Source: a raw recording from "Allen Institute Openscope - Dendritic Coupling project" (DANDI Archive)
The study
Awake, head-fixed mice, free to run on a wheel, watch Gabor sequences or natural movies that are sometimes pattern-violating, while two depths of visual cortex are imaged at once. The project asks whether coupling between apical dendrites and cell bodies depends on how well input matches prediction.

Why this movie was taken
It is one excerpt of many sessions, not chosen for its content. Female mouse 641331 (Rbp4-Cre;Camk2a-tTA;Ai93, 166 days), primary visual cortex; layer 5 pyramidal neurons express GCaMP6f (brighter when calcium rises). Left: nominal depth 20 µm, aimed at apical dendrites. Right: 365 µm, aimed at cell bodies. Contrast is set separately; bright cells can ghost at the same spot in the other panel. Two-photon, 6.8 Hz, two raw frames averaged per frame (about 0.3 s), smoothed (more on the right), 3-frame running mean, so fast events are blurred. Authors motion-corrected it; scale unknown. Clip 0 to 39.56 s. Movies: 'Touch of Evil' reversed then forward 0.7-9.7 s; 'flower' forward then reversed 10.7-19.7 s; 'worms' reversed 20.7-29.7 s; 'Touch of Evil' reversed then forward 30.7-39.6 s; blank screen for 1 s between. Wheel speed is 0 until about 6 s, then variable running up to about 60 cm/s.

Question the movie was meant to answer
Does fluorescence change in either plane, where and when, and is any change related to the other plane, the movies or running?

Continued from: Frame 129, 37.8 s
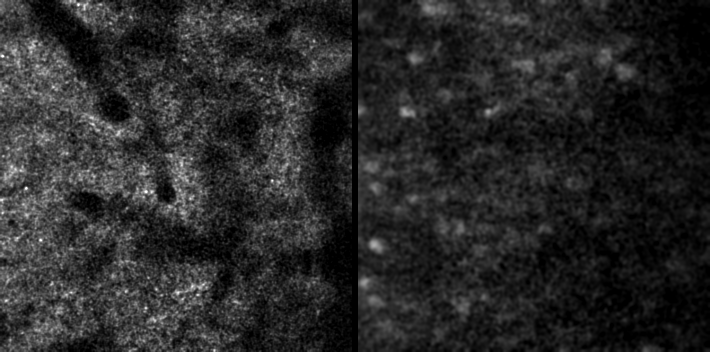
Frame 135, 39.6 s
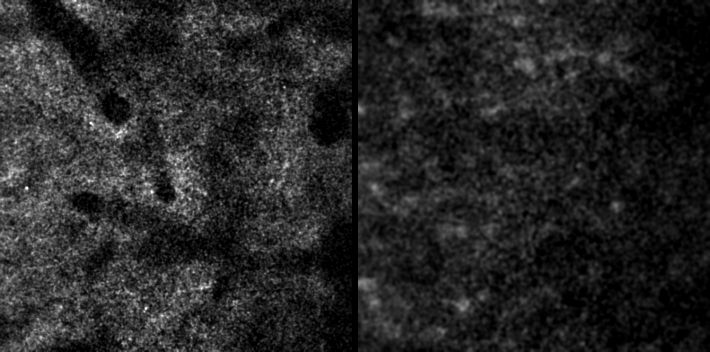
Layer 5 ends the recording nearly quiet, and the diffuse signal sinks in both planes to its lowest level of the recording by about 38.7 s. Running slows to a few cm/s on average over these last seconds, but the decline began before that, so running alone does not explain it. The lower-left-edge soma loses its calcium from 38.1 s and is nearly background by 38.7 s, and the remaining upper somata fade too, as expected once spiking stops. Only a soma near the bottom keeps a modest signal, and a small one across the field appears weakly from 39.3 s. At the matching point of the first showing, 8.3–8.9 s, two somata fired intensely. Neither burst recurs here, further evidence that the images alone do not set layer 5 firing; running state or spontaneous activity probably matters.

In the tuft plane, a long thin process beside the far-edge vessel emerges by 38.4 s, persists through 39.3 s and dims by 39.6 s, as the short lower process also weakens. Local dendritic calcium could explain this without strong somatic firing, but vessel borders change clearly from about 38.7 s, so tissue movement is at least as likely, and no soma is traceable.

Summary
Layer 5 pyramidal neurons combine input to their basal dendrites and somata with feedback reaching tufts near the pia; in other work, tuft calcium spikes promote bursting. In this movie, layer 5 somata fired sparsely and in turn. Individual cells brightened, probably through bursts, then lost calcium over roughly one to three seconds, and several fired again later. A left-edge soma decayed from 0 to 2.1 s, before running began. Small groups followed during every film, with strong events around 8.9, 11.5, 17.7, 20.4, 27.5, 31.6 and 36.6 s, most somata together near 13.3 s, and lulls near 5-6, 29-31 and 33.7-34.2 s. Tuft calcium was mostly local and brief. Broader dendritic brightening came at 5.9-7.4 s, near running onset, and at 15.4-15.9 s, partly along the same branches, while one long branch was active at 12.4-13.0 s. Tissue movement may have contributed to several of these. The diffuse background rose and fell almost in parallel in both planes, and by 39.6 s both were nearly quiet.

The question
The movie answers partly. Fluorescence clearly changes in both planes: scattered somata turn over throughout (compare 12.1, 16.5 and 27.8 s), while dendrites brighten mainly at 5.9-7.4, 12.1-13.0 and 15.4-15.9 s. The planes share their diffuse background (correlation 0.93), but another recording of this mouse at rest shows nearly as much sharing (0.81), and vessel interiors brighten too. Summed neuropil activity, out-of-focus light and common optics are therefore not separable, and running is not required. Coupling of individual neurons is not shown. Bright somata leave a faint spot of about a tenth their size at the same shallow position, as crosstalk would. Strong somatic firing at 17.7-18.3 and 27.5 s lacks a branch-wide tuft event, but no soma could be traced to its tuft, so independence is not shown either; in other work this coupling was high and unchanged by vision or locomotion (PMC6974354). Some activity follows film onset: background rose in both planes within about 1.5 s of both "Touch of Evil" onsets, and one upper soma brightened each time. Otherwise the repeated film did not reproduce the somatic sequence (8.9 versus 39.3 s). Running onset coincides with brightening in both planes once, with possible movement, so neither cause is established.

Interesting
1. A left-edge soma is intense at 0 s, during rest and a blank screen, and the soma at the same position is intense again at 17.7-18.3 s, during "flower", and at 27.5 s, during "worms", both while running. It may burst spontaneously or have broad tuning. Its identity is fairly certain from its position; the cause is not. Many repeats sorted by image and running would test this.

2. Some somata shared episodes and others did not. Two upper-right neighbours rose and fell together at 35.4-37.8 s, and an upper-left soma and one of the lower pair were active together at 13.0-13.9 and 19.5-20.4 s. The two neighbours of that lower pair diverged at 13.3-13.9 s and fired in succession at 20.1 and 21.6 s. Shared input might bind some cells but not others. Confidence is low from one or two episodes. Trial-to-trial correlations with neuropil correction, then paired recordings, would help.

3. A long oblique dendrite and a process beside the round vessel lit at both 6.5-7.1 and 15.4-15.6 s, whereas a curved segment was strong only at 15.6-16.2 s and outlasted them. The recurring branches may belong to one tuft and the curved one to another neuron, since branch-specific events were rare in other work (PMC6974354). Confidence is low because vessel borders also shifted. Sparse labelling with volumetric imaging and a calcium-independent reference dye could separate these explanations.

